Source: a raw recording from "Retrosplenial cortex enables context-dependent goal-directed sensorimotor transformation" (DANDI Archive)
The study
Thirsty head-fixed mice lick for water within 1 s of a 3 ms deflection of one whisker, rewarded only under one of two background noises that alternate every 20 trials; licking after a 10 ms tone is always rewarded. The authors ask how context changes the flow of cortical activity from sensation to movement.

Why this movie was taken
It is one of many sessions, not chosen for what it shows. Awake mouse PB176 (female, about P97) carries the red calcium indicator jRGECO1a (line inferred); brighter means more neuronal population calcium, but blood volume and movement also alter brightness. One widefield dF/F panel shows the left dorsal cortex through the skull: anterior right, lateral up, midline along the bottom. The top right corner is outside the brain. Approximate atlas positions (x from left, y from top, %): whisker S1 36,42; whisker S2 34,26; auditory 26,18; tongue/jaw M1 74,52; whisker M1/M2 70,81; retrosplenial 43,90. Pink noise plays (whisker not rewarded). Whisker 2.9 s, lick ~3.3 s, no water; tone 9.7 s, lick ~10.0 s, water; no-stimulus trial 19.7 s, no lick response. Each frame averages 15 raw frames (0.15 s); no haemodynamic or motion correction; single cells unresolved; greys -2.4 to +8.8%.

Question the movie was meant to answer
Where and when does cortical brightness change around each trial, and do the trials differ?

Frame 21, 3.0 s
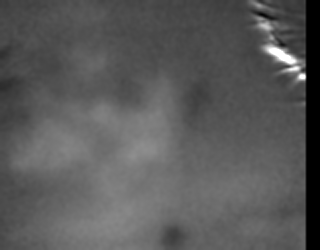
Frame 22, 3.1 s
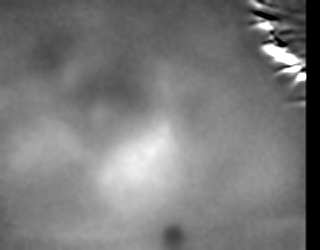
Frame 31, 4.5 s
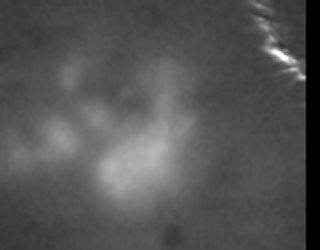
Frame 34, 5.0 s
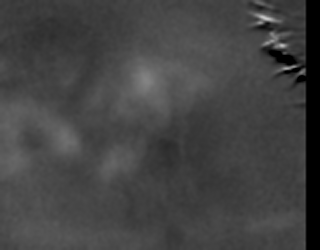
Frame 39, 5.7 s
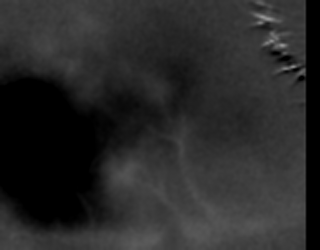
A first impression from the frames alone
Repeated sequence of orofacial silence, burst, then frontal patch. Seen, with notes: orofacial or adjoining S1 goes dark, then fires strongly, and a frontal patch follows at 1.4-1.7, 6.2-6.5, 8.6-9.0 and 27.6-28.1 s, with no reported trial event. At 28.1 s both patches are visible together. The edge is steady in at least the 8.6 and 27.6 s events. Established: S1 and motor cortex are reciprocally connected. Inference: a synchronized burst after a pause could drive motor cortex without a lick. If so, comparing such events with licks would show what else a lick requires. Unreported mouth movement is the main rival.

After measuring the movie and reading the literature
Brief cortical silences rebound, then frontal cortex brightens
Four times outside trials, a patch of one mouse's touch cortex went dim, flashed bright within about 0.15 s, and a frontal motor patch peaked 0.15 to 0.3 s later; what causes this, and whether the mouse moved its mouth or licked, cannot be told from these movies.

First, what could not be tested: there is no face video, lick record between trials, pupil or electrical recording in these files, and frames are 0.15 s averages. So neither the cause of the sequence nor its occurrence without a lick is known.

What is seen: four times outside trials, a patch of primary somatosensory cortex dims, flips bright within one frame, and a frontal motor patch then peaks. The flips are 5.7-7.5 % dF/F when the typical largest rise is 0.93 %. The frontal patch peaks one or two frames later in 4 of 4, beyond chance and beyond the brain-wide signal. Its half-rise is also later in 4 of 4, by about 0.05-0.10 s, and all 5 strong frontal rises outside trials accompany or follow an S1 burst. The first reader's observation stands for this movie.

It is less specific than proposed. The S1 focus lies between the whisker and tongue/jaw points. The frontal site dips as well and starts recovering in the same frame as the burst. Other motor and retrosplenial points rise too. Only 5 of 12 S1 dimmings were followed by a burst, though this is more than at random times. Posterior cortex is often dark beforehand, but so it is at 56 % of random times, so I no longer count that as support.

In the other movies, S1 flips appear in 4 of 4 calcium recordings and, at the same absolute size, in 0 of 1 calcium-insensitive recordings. A scaled detector finds three small flips in the control, mostly shared by the whole brain. Frontal half-rise is later in 5 of 5 events in this mouse but 14 of 20 in three others; over all 25 events the frontal peak is later in 13, simultaneous in 10 and earlier in 2. In one mouse the frontal rise is not separable from the global change.

My reading, at about 58 %, is silent-to-active transitions of quiet wakefulness that engage S1 and linked frontal cortex together. That the dimming is neuronal silence is inferred. Such waves are established in resting rodents, awake cortex shows local 1-4 Hz waves, and thalamic spikes accompany wide cycles of inhibition and excitation. Small mouth movement or licking is the main rival: the bright edge jumps after 2 of 4 bursts, which is no more than at random times, and it gauges the mouth poorly. Direct S1 drive fits the order in this mouse but not consistently in others.

The passages read in the source paper give trial averages and zero-lag correlations, not these events. Next: detect S1 flips over whole sessions at 100 frames/s and align frontal onset to the existing jaw, whisker and lick tracking.

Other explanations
1. Unreported facial, jaw or whisker movement, or spontaneous licking (about 22 %). For: the bright edge jumps within two frames of 2 of 4 bursts (6.3 and 27.75 s), and the 6.3 s event is followed by the blob also seen around licks. Against: 2 of 4 have no such jump, and 37 % of random times do (p 0.47), so the edge shows no link. The edge is a poor gauge of the mouth; not excluded.
2. S1 burst drives frontal cortex (about 14 %). For: S1 half-rise first in 4 of 4 main events and 5 of 5 in this mouse; 5 of 5 frontal rises accompany or follow an S1 burst. Against: only 14 of 20 in other mice, peak same-frame or earlier in 12 of 25, frontal recovery begins in the same frame, and a common (for example thalamic) input with different local delays gives the same picture. Events are aligned to the steepest S1 pixel, which favours an early S1 time. No silencing.
3. Blood, motion or processing artefact (about 4 %). Against: one-frame local rises of 5.7-7.5 % with whole-brain rises of 0.4-1.2 %; tdTomato maximum 1.63 %. For: vessels visible in frames 40-43; with a threshold scaled to its own noise, tdTomato gives 3 flips, small (0.82-1.63 %), one of them fully and one mainly whole-brain.
4. Interictal-like events (about 2 %): focal and fast, but near trial responses in size; no electrical record.

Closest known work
Nearest opened: PMC5401891 (passages): voltage imaging of slow waves as silent/active alternations, local or global, with conserved cross-area motifs; its introduction cites them in resting wakefulness. Same kind of event; differs in reporter, in centring on global events under anaesthesia up to awakening, and in a window missing far frontal cortex. What is left as new: a local S1 dark-to-bright flip paired with one frontal patch in awake, task-engaged mice, in 4 of 4 events of one movie; a small addition.
PMC10015011 (passages): awake voltage waves, mostly 1-4 Hz, with more local sources, sinks and saddles than under anaesthesia; no S1-frontal sequence in the passages read.
PMC5328594 (passages): awake GCaMP motifs; thalamic spikes tied to wide cycles of cortical inhibition/excitation; spike-triggered averages.
PMC10328504 (passages): deep stimulation in awake mice gives about 125 ms off then rebound, with thalamic bursts; evoked.
PMC12088680 (abstract only): hand-evoked S1 then M1 about 10 ms later, attenuated in M1; evoked, faster.
PMC5444901 (abstract only): up/down transitions in quiet wakefulness.

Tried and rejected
- Display, averaging or excerpting: each frame averages 15 raw frames, so lags under 0.15 s are interpolated and a fast oscillation could be blurred or aliased into single-frame flips; the per-pixel 25th percentile sets where 'dark' begins but cannot make a dark-then-bright order. The 30 s excerpt limits this to 4 events. A projection is not involved.
- Trial-driven: all four lie outside the excluded trial windows.
- Chance pairing: random-time null rejected here.
- Purely global brightening: frontal residual survives here, but not in PB185 (p 0.132).
- Fixed lag: rejected across mice. The 0-3 frame peak search from a shared trough favours 'later'; half-rise was run for this reason.
- My earlier use of posterior darkness as support: withdrawn as specific evidence (56 % of random times).
- My earlier stress that dimming does not predict bursts: narrowed; it raises their rate (5 of 12 against 0.08), and in PB187 and PB185 (6 of 10 against 0.20; 4 of 13 against 0.10), not clearly in the other two movies (p 0.22, 0.07).
- PB188 flips so often (56 % of random times precede a burst) that its pairing is weak evidence.

